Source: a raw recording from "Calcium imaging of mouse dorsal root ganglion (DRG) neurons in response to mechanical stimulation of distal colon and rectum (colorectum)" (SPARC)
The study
The authors record calcium signals in ganglia still connected to the excised distal colon and rectum (colorectum), to characterise how colorectal afferents respond to acidic hypertonic solution and inflammatory soup, and to map where these neurons lie. Mechanical stimuli (distension, mucosal shear) come first.

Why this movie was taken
It is one of many routine recordings across ganglia, imaging layers and stimuli. This is the S1 ganglion of a male mouse, 26.4 weeks, zymosan group. VGLUT2 sensory neurons express GCaMP6f (brighter when calcium rises). The file name suggests graded distension, probably steps from 15 to 60 mmHg; onset times are not recorded. Widefield; 175 frames over about 35 s, timed from this mouse's other recordings; one frame in 12 of 2100 kept, so brief events can be missed. Scale unknown. Top: fluorescence as deposited, reduced in size. Bottom: same field, aligned, showing each spot's rise over baseline relative to its surroundings (black none, white 4%), lightly smoothed in space and time. It hides field-wide changes, and movement, focus shifts or debris can light it up; rings or crescents are probably dust. Only a small share of the neurons serve the colon. Nobody selected this recording for its content; it may be uneventful.

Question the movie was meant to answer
Do any neurons in this ganglion change their calcium signal during the probable distension, and if so, which and when?

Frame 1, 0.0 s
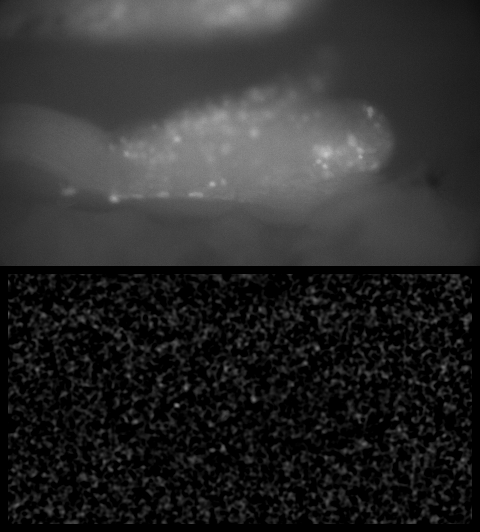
The S1 dorsal root ganglion houses the cell bodies of sensory neurons, each with one axon branch running to the periphery and another to the spinal cord. A small share of them innervate the colorectum. When distension stretches their endings in the gut wall, mechanically gated channels depolarise them and action potentials travel centrally. Spikes that invade the soma open voltage-gated calcium channels, and GCaMP6f in these VGLUT2 neurons brightens; a train should give a quick rise and a slower decay as calcium is cleared. The probable graded distension therefore asks which somata are recruited, and at which step. Prior zymosan treatment may have sensitised them, but this movie alone cannot test that.

At the start the ganglion looks largely quiet. Somata are clustered along one margin and at the rounded end, with paler, probably fibre-rich tissue between and beyond them. Their uneven brightness mostly reflects differences in expression, depth and resting calcium, so a bright cell is not necessarily a firing one. The change map is close to noise. A few faint points coincide with bright somata, most clearly one in the cluster nearer the tapering end; these could be slight residual calcium or early bleaching, and one frame cannot decide.

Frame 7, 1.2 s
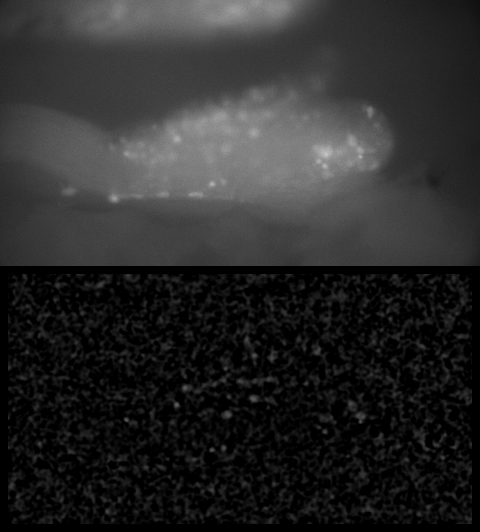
No neuron shows a convincing calcium response in this first second or so, so there is no sign yet that distension has recruited a colorectal afferent. Instead, many of the brighter somata, along the cell-rich margin, in mid-ganglion and at the rounded end, share a very faint elevation. It is present together from about 0.2 s and then stays nearly flat, with none of the steep rise and slower decay expected of a spike train.

Only a small share of these neurons serve the colon, so a weak, simultaneous offset in so many cells fits poorly with gut-specific firing. In the deposited fluorescence these somata hold the same contrast with their surroundings, to within about 0.1% on average, so the offset probably reflects where the map's baseline was set rather than calcium or bleaching. The soma singled out at 0.0 s has not grown brighter, which weakens the case that it was starting a response. Either the gut is not yet being stretched, or any firing is too sparse to show.

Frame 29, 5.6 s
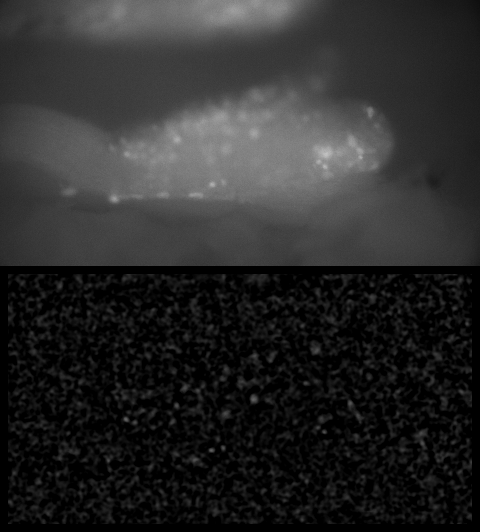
One mid-ganglion neuron probably fires briefly in this interval, before anything suggests recruitment by distension. A dim soma beside a brighter one rises within about half a second, peaks near 1.7% at 3.0 s and is back at baseline by about 4 s. That steep rise and slower decay, in place, is what a short burst or even a single spike should produce. The tissue is still and no other spot lights with it, so movement is a poor explanation, although the soma lies at the edge of a probable dust shadow. In the shear recording of this ganglion the same spot starts about 1.8% bright and fades over about 1.2 s. This neuron is therefore probably spontaneously active, and nothing ties it to the colorectum.

The other somata stay quiet. The faint elevation they share persists, but their own fluorescence is flat, so it does not look like a transient or like bleaching. One bright mid-ganglion soma stands out a little more now, but it was already faintly raised at 1.2 s and has fluctuated since, so it is only a cell to watch. At the rounded end the signal has become a thin streak rather than a cell-shaped spot, which suggests slight tissue movement. No visible neuron yet shows the sustained rise expected if distension had begun.

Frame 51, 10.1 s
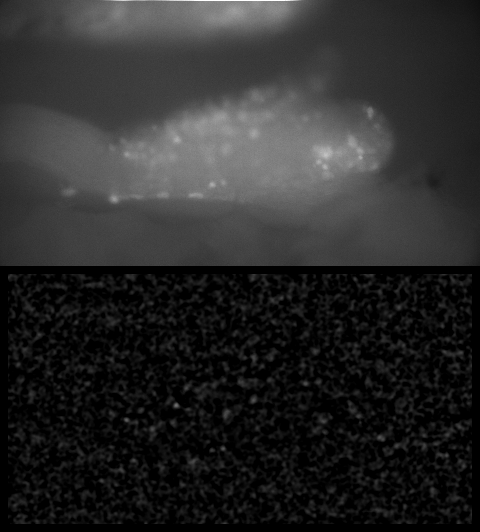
No soma shows the steep, sustained rise of a recruited afferent to 10.1 s, although the first distension step has probably begun. In this mouse's L6 recordings of the same stimulus, several afferents brighten from about 6.3 s. If the protocol runs to the same clock, the same pressure is now stretching the gut here, yet none of 95 measured somata gains more than about 0.5%. Earlier work found roughly a third of S1 colorectal afferents responsive from the lowest pressure, 15 mmHg (PMC6513768), so such cells are either absent from this plane or too weak to see.

The mid-ganglion neuron flagged at 5.6 s stayed faintly raised until about 8.6 s and has since sunk close to the noise. Without a visible onset, that slow fading does not read as recovery from a spike train, so it is no longer a candidate. The faint elevation shared by many bright somata is slightly weaker, but their own fluorescence remains flat, so neither bleaching nor calcium clearance is needed to explain it.

One soma in the cell-rich margin toward the tapering end is a little clearer now, but it has flickered at this level before. The streak at the rounded end comes and goes, still suggesting slight movement. Brief firing between the kept frames could be missed.

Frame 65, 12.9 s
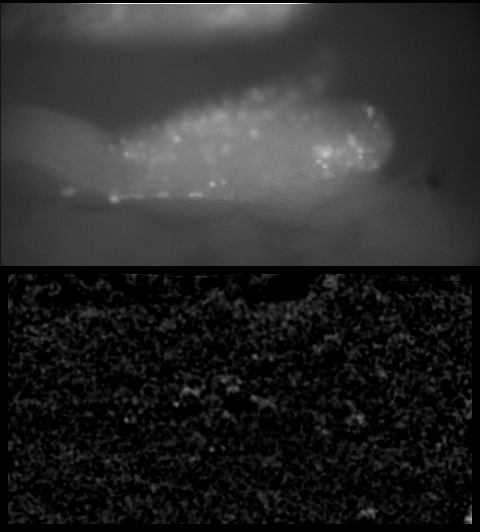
The ganglion now appears to be moving, but no soma shows a clear calcium response. Until about 11.9 s the neurons only flickered as before, and nothing changed near 11.5 s, when L6 afferents in this mouse's other recordings stop responding to the probable first step. From 12.5 s, and more clearly at 12.9 s, patchy rises appear together along the cell-rich margin, in mid-ganglion and among the somata at the rounded end. One mid-ganglion spot stretches into a streak beside its soma rather than brightening as a cell-shaped whole. Patches also appear outside the ganglion, and a dark area with a faint rim forms over the neighbouring tissue, where sensory firing would not be expected. A small displacement explains this pattern better than simultaneous recruitment of many afferents.

The movement is probably tied to the stimulus. This mouse's other distension recordings, including one of the L6 ganglion, move at nearly the same moment, whereas a shear recording of this ganglion shows no such jump. The distending system is probably starting to pull on the attached gut and nerve, so a second step may be arriving. The spot at the rounded end is worth following: a real transient should remain in one soma once the tissue settles.

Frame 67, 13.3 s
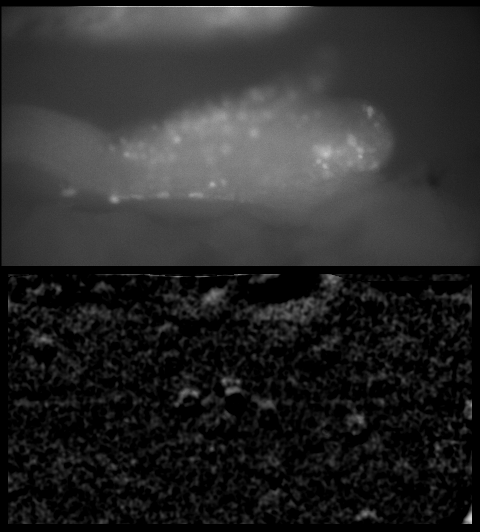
The preparation is being displaced, and still no afferent shows a calcium response. The ganglion shifted quickly between 12.9 and 13.1 s and largely held its new position at 13.3 s: the recording's edge jumped while the somata stayed in place, as expected if the deposited images were already stabilised. The mid-ganglion rises have sharpened into crescents, each with a dark patch on the same side. Crescents appear at the same places in the L6 ganglion's recording, so they mark dust fixed in the light path with tissue sliding beneath it; firing somata would brighten as whole cells.

The spot among the somata at the rounded end looked partly ring-shaped at 13.1 s and has not kept climbing, so it is a weaker candidate. Several soma-sized points seen at 12.9 s have faded.

The neighbouring tissue's brighter rim suggests that it moved relative to the ganglion. L6 afferents in this mouse begin responding at about 13 s, so this kick probably marks the start of a second pressure step. If so, the step has not visibly recruited a neuron here.

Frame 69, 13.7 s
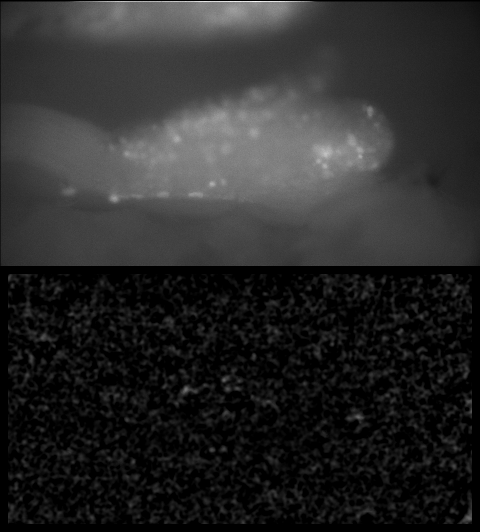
The ganglion is sliding back toward its earlier position, and still no neuron shows a convincing calcium response. Between 13.3 and 13.7 s the recording's edge returned most of the way, while the mid-ganglion crescents and the neighbouring tissue's rim faded together, as expected if movement rather than firing produced them. The sideways shift has therefore been brief, lasting about a second.

The ganglion has not fully recovered, however. The somata lost a little contrast as the shift began and have kept that loss, which suggests that the tissue still lies at a slightly different depth. A brief kick followed by a small, held change in depth fits the start of a sustained pressure step, and this mouse's L6 recordings show the same kick, so a chance disturbance is less likely.

The spot among the somata at the rounded end has dimmed and flattened as the tissue returned, so it is now a poor candidate, though not quite gone. Two faint points match the pair of bright somata near the ganglion's opposite margin. They are barely above flicker and appear side by side, so a slight effect of movement is the likelier cause unless they climb.

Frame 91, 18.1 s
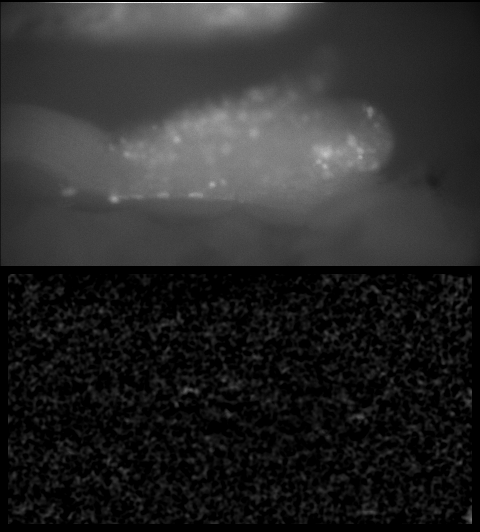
The ganglion has probably been through a second distension step and its release, without a convincing calcium response in any afferent. The somata slowly lost contrast until about 17.3 s, as they would if the tissue were drawn out of focus, and recovered about half of that loss by 17.7 s. On average over this period, 21 of 95 measured somata dimmed by more than 0.5% and only five brightened by as much. L6 afferents in this mouse respond over the same stretch and fall off near 17.5 s. The edge shift at 17.9 to 18.1 s therefore looks like the gut being released, not a new disturbance.

The remaining candidates look like products of this movement. The spot among the somata at the rounded end lasted until 14.5 s, was lost in the noise from 15.1 to 17.3 s, and returned faintly at 18.1 s with the mid-ganglion streak, just as the tissue shifted. The paired points near the opposite margin vanished by 14.5 s without climbing.

The bright spot at the tapering end of that margin gained up to about 1.6% as other somata blurred, flickered into view at about 17.3 s and was gone by 18.1 s. A cell brought nearer to focus would do this, and its shared timing makes firing less likely.

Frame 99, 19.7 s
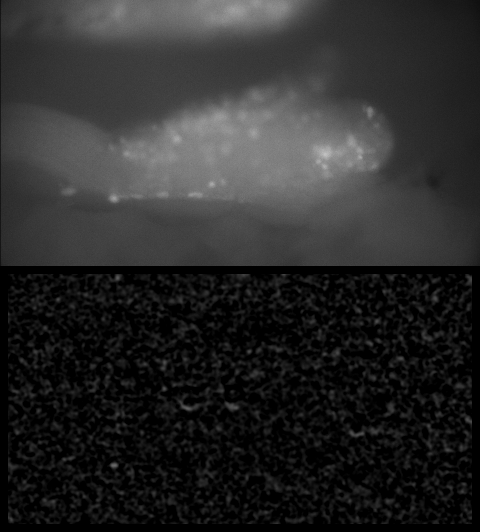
No afferent shows a convincing calcium response to 19.7 s; instead the ganglion is kicked one way and then pulled the other. The recording's edge stays only slightly displaced until 19.1 s, jumps at 19.3 s in the same direction as the kick at 13 s, and reverses by 19.5 s. The mid-ganglion arcs and the spot at the rounded end follow it: they are gone by 19.5 s and reappear at 19.7 s as crescents on the opposite side. Calcium clearing from a soma would fade in place, not flip sides. The rounded-end spot flips with the others, which all but removes it as a neuronal candidate and suggests fixed dust.

Many somata also lose contrast abruptly between 19.3 and 19.7 s, so the tissue has moved in depth as well. In this mouse's L6 recordings a similar kick is followed by afferent responses from about 19.3 s. A third, stronger pressure step pulling through the attached nerve is therefore the likeliest cause here.

The bright spot at the tapering end of the opposite margin has risen again at 19.5 and 19.7 s. It is compact, but it rose with the reversal and behaved similarly at 17.3 s, so movement toward focus is likelier unless it follows a course of its own.

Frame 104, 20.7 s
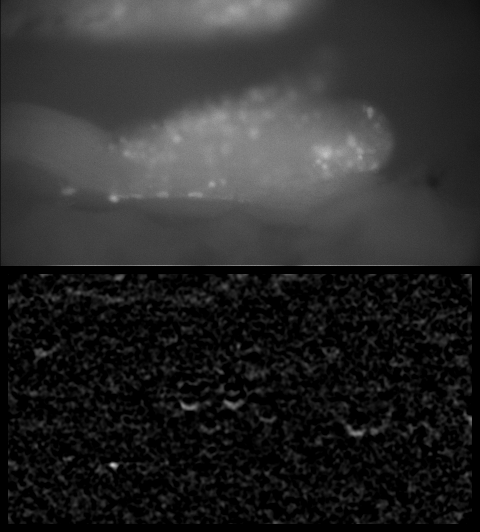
The ganglion keeps being drawn past its baseline position, and no afferent yet shows a clear calcium response. From 19.7 to 20.7 s the mid-ganglion and rounded-end crescents strengthen on the side they flipped to. Fainter arcs join them, along with a patch outside the ganglion, and the recording's edge reappears. The rounded-end spot now looks like part of a wider arc, which further supports dust. Most somata go on losing contrast, so the tissue is also still moving out of the focal plane. A step in gut pressure, with the tissue yielding to the pull, fits this steady course, and L6 afferents in this mouse are responding at the same time.

The bright body at the tapering end of the opposite margin has now persisted and climbed for about a second, staying compact. It is the only cell-like object that gains clearly while most others dim. Its rise parallels the displacement, however, and it becomes slightly narrower as it brightens, as an object coming into focus would. Calcium entry would be better supported if it decayed gradually in place after the crescents faded or reversed.

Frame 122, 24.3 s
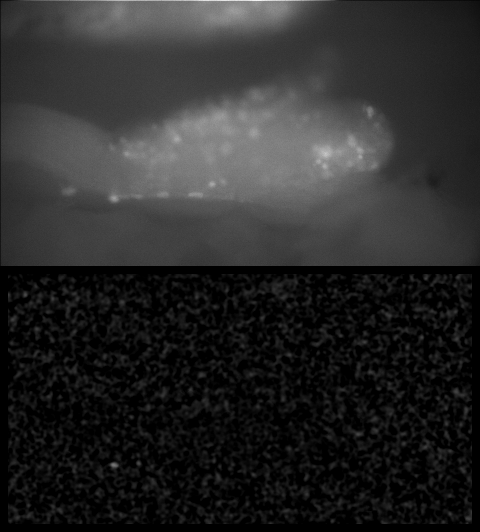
The ganglion is held displaced and then released quickly, still with no convincing recruitment of an afferent. The crescents in mid-ganglion and at the rounded end stay nearly constant to 23.9 s, and all are gone at 24.3 s, when the recording's edge shows on the opposite side. Counted from the reversal at 19.5 s, the hold lasted about 4.6 s, close to the 5 s pressure steps this kind of preparation has been given before (PMC6513768). L6 afferents in this mouse respond over the same period. The hold is therefore probably the third step, with the gut pulling through the nerve.

During the hold, about half of 95 measured somata lost more than 0.5% of their contrast, so the ganglion was also drawn out of focus. The bright body at the tapering end of the opposite margin, up about 3%, is the main exception. It rose with the pull and drops sharply with the crescents. GCaMP6f can decay fast, but in another recording of this ganglion, focused at a different depth, its neighbours brighten with the pull more than it does, so a change of focus is likelier than firing. A faint remnant persists in place, so a small calcium component is not excluded.

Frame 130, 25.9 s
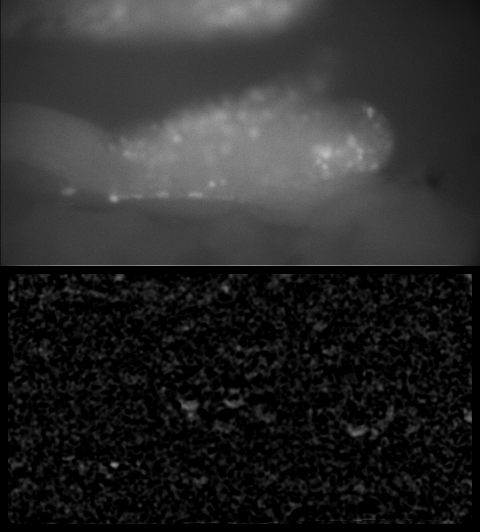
No afferent shows a convincing calcium response to 25.9 s; after about a second of quiet, the ganglion swings abruptly again. Through 25.3 s the somata stay near the noise, and only a faint ringed patch over tissue outside the ganglion rises and fades. That pause gives a clean view after the probable third step, and no soma is left glowing. The recording's edge moves further the same way at 25.7 s, then jumps to the opposite side by 25.9 s as crescents return in mid-ganglion and at the rounded end.

This kick and reversal repeats the sequence at 19.3 to 19.5 s, and L6 afferents in this mouse begin responding at about 25.8 s. It is therefore probably the start of a fourth and highest pressure step, preceded by a brief jolt as the system switches.

The bright body at the tapering end of the opposite margin faded by 24.9 s and reappears with the crescents. The remnant I left open at 24.3 s as possible calcium is therefore more likely incomplete recovery of focus. One mid-ganglion point at 25.7 s is now beside a crescent, so it is not yet a candidate.

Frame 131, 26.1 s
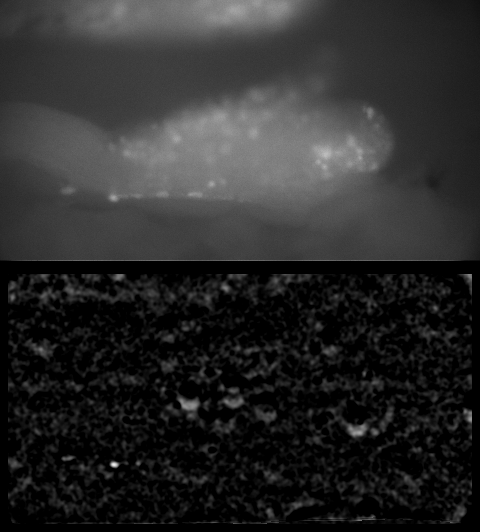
The ganglion is displaced further in the direction of the earlier hold, and still no afferent shows a convincing calcium response. Between 25.9 and 26.1 s the recording's edge moves further inward while the somata hold their places. The mid-ganglion and rounded-end crescents strengthen together, each with a dark patch on the same side, the paired pattern expected when tissue slides under fixed dust. Somata across the ganglion lose contrast together, already more than during the earlier hold, so the tissue has also moved further out of focus.

The bright body at the tapering end of the opposite margin climbs with the crescents, and a separate bright body beyond it now appears as a flattened streak. Two bright objects rising with the shift fit a change of position and focus better than two neurons recruited together, although firing hidden beneath the movement cannot be excluded. The mid-ganglion point from 25.7 s has faded beside its crescent, so it is no longer a candidate.

A larger pull in the same direction is what a higher pressure step should produce. Similar displacements at this time in the mouse's other distension recordings make a chance disturbance unlikely.

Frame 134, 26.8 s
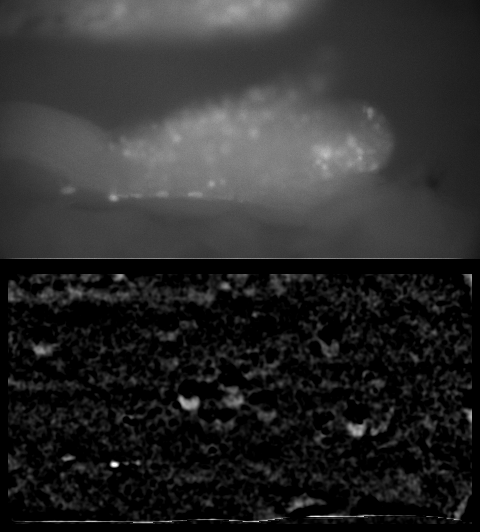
The ganglion is still creeping in the direction of the jump at 25.9 s, more slowly now, and no afferent shows a convincing calcium response. The recording's edge moves a little further inward by 26.8 s while the somata keep their places. The mid-ganglion and rounded-end crescents persist with their dark partners, and a patch over tissue outside the ganglion strengthens alongside them. That patch has no reason to follow sensory firing, so continued sliding explains all of them together.

The bright body at the tapering end of the opposite margin stays at the top of the map's range. In the deposited fluorescence it is about 4% above its start and has levelled off, so no later rise is hidden by that limit. Faint points beside it and the flattened streak beyond it are also still raised, as a row of bright objects moving together would be.

A fast shift followed by slow creep suggests tissue yielding to a pull through the nerve. Given the matching displacement in this mouse's other distension recordings, a held pressure step is the likeliest source; whether the creep reflects the gut wall or the nerve and its attachments is a guess.

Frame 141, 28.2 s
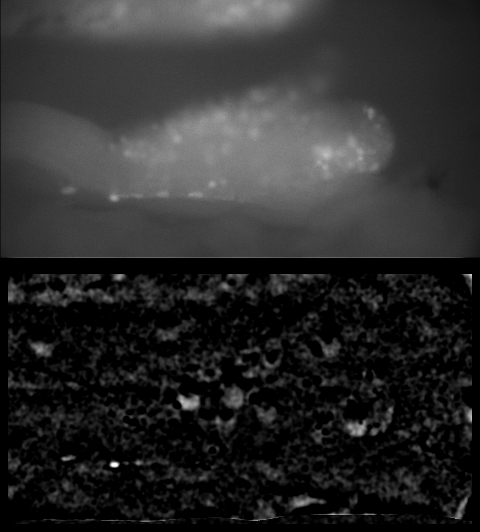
The ganglion stays displaced and still creeps slightly, and no afferent shows a convincing calcium response. The recording's edge moves a little further inward by 28.2 s. The established crescents barely change, while a curved rim near the cell-rich margin becomes clearer from about 27.4 s, again resembling dust or a blurred cell more than a filled soma.

One mid-ganglion patch looks rounder, but it lies where a dust shadow was uncovered and has not climbed distinctly, so it is a weak candidate. One of the paired somata near the opposite margin now has a dark centre and faint rim. Its peak has dropped by roughly a fifth while the tissue is displaced, which indicates defocus rather than calcium entry. The bright body at the tapering end, in contrast, stands taller and narrower than at the start, so it has come nearer to focus.

This position has now lasted over two seconds. It fits a held pressure step better than bath or stage drift, because the mouse's other distension recordings hold a similar displacement at the same time and a shear recording does not. The step has not visibly recruited these neurons, but the blur would hide small responses.

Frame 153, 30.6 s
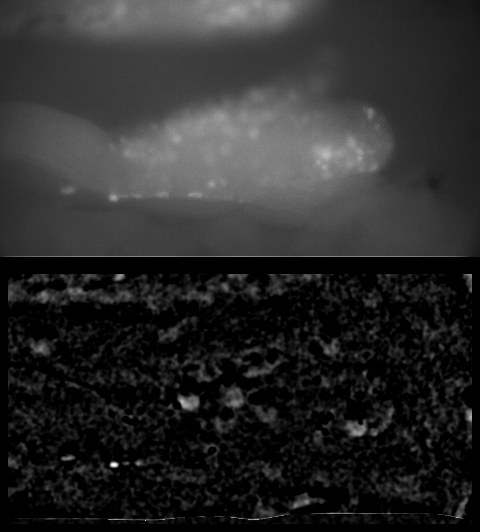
The ganglion holds its displaced position through 30.6 s, and no afferent shows a convincing calcium response. This hold has lasted 4.7 s, almost exactly as long as the earlier one from 19.5 s. Two holds of equal length, each close to the 5 s pressure steps used in earlier work (PMC6513768), are hard to explain by drift and fit a timed distension step. The recording's edge creeps only slightly further inward.

The deeper pull also blurs more cells: 66 of 95 measured somata have lost more than 0.5% of their contrast, against 46 in the earlier hold. The loss grows with the probable pressure.

The rounded mid-ganglion patch neither climbs nor decays in its own way. It stays steady and then dims slightly at 30.6 s, along with the crescents and the patches outside the ganglion, so it is no longer a useful candidate. Steady firing could give a flat signal, but not one shared with dust and non-neuronal tissue. The bright body at the tapering end persists near the map's limit, and the dark-centred soma of the pair has not filled in. If this is the highest step, these visible neurons have not detectably responded to it.

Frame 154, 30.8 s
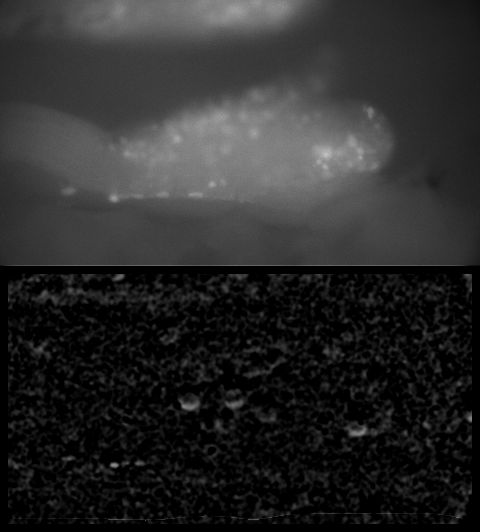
The ganglion is released abruptly after about five seconds of displacement, and still no afferent shows a convincing calcium response. In the 0.2 s from 30.6 to 30.8 s the recording's edge moves back outward, so the tissue is close to its starting position. The mid-ganglion and rounded-end patches dim together and thin into crescents, and the patches outside the ganglion fade with them. What remains is probably partly the map's time smoothing across the jump.

The rounded mid-ganglion patch now shows a crescent like its neighbour's, which supports dust over a soma that had been firing steadily. The bright body at the tapering end also falls sharply in step, again favouring a return of focus over calcium clearance.

A fast onset, a hold with slow creep and a fast release have now occurred twice, and L6 afferents in this mouse fall off at about the same time. A drop in pressure at the end of the probable highest step, relayed through the nerve, is the likeliest cause.

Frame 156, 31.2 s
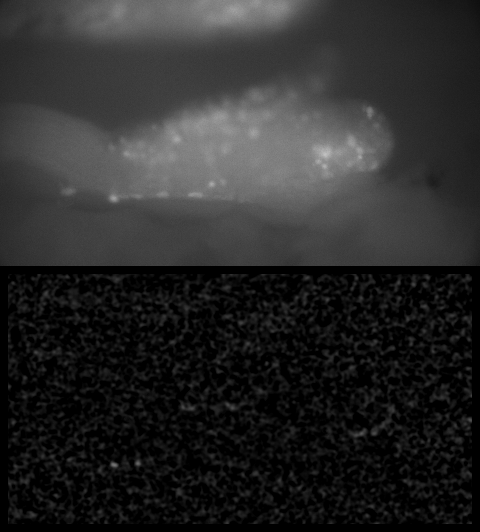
The ganglion has settled back near its starting position, and no afferent shows a convincing calcium response. The recording's edge, still just visible at 30.8 s, is gone by 31.0 s. The mid-ganglion and rounded-end crescents shrink together and are almost lost in the flicker by 31.2 s. That shared fading over about 0.4 s fits the end of a displacement, spread out by the map's time smoothing, better than several somata clearing calcium at one rate.

The bright body at the tapering end of the opposite margin has dimmed too, but it and one neighbour along that margin remain as faint, compact points. Other somata are still slightly below their starting contrast, so incomplete recovery of focus is again likelier than lingering calcium.

If this release was the fall in pressure after the highest step, it left no visible afterglow in any soma, as might follow a strong spike train. In L6 of the same mouse, one strongly driven neuron stays bright for more than a second beyond this point. Weak or brief firing could still have gone unseen here.

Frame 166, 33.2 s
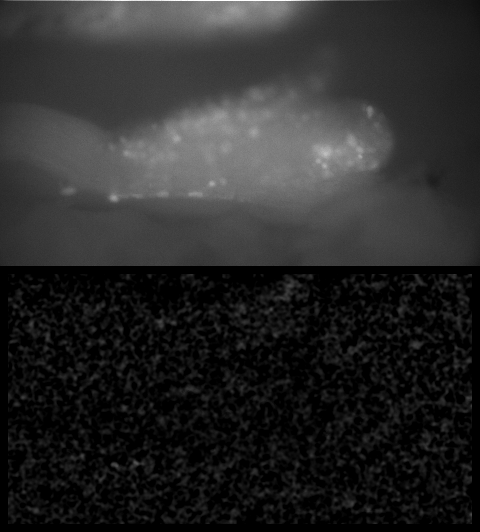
The ganglion is quiet again after the release, and no afferent shows a convincing calcium response to 33.2 s. The last mid-ganglion and rounded-end crescents sink into the flicker by about 31.8 s, and no soma there stays raised, so there is still no afterglow from a strong spike train.

The bright body at the tapering end of the opposite margin and its neighbour nearly vanish by 32.2 s, then return faintly as small streaks by 32.8 s. Many other somata remain slightly below their starting contrast, so the tissue has not quite regained its original depth. Dimming and returning together, without a steep rise, fits that residual shift better than slow calcium clearance.

From about 32.2 s a diffuse patch grows at the border of the neighbouring tissue, outside the ganglion, and the recording's edge is visible again at 33.2 s. The preparation is therefore probably still creeping slightly, much as it did in the quiet second after the 24 s release. Slow relaxation after the pull or bath drift could do this; neither has visibly recruited a neuron.

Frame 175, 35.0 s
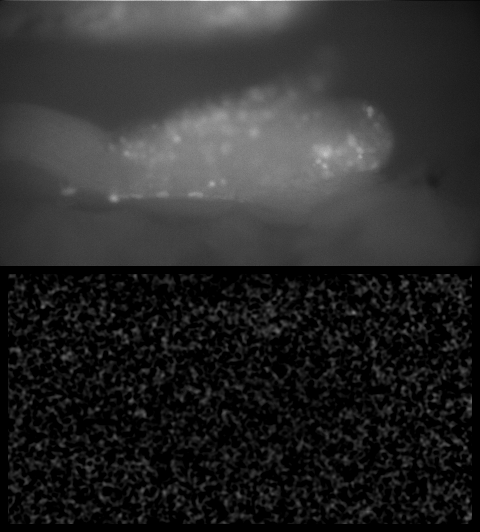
The ganglion ends the recording quiet, and no afferent shows a convincing calcium response to 35.0 s. The faint streaks at the bright body of the tapering end and its neighbour are lost in the flicker by 33.8 s, with no rise of their own, so nothing suggests lingering calcium there. The diffuse patch at the border of the neighbouring tissue wavers until 34.6 s and is less distinct at 35.0 s, while the recording's edge still shifts slightly, so small movements probably continue. The stronger grain everywhere at 35.0 s probably reflects less time smoothing at the end of the recording, not activity.

Over the whole movie, the one rise that behaved like calcium was the brief transient in a mid-ganglion soma at about 3 s, before any probable step. The larger rises followed displacement, and no soma kept a clear glow after release. The displacements match, in timing and sequence, those in this mouse's other distension recordings, so pressure steps were probably delivered even though this file does not record them. The visible neurons may not serve the colorectum or may have stayed below threshold; brief, weak, deep or movement-masked firing could have been missed.

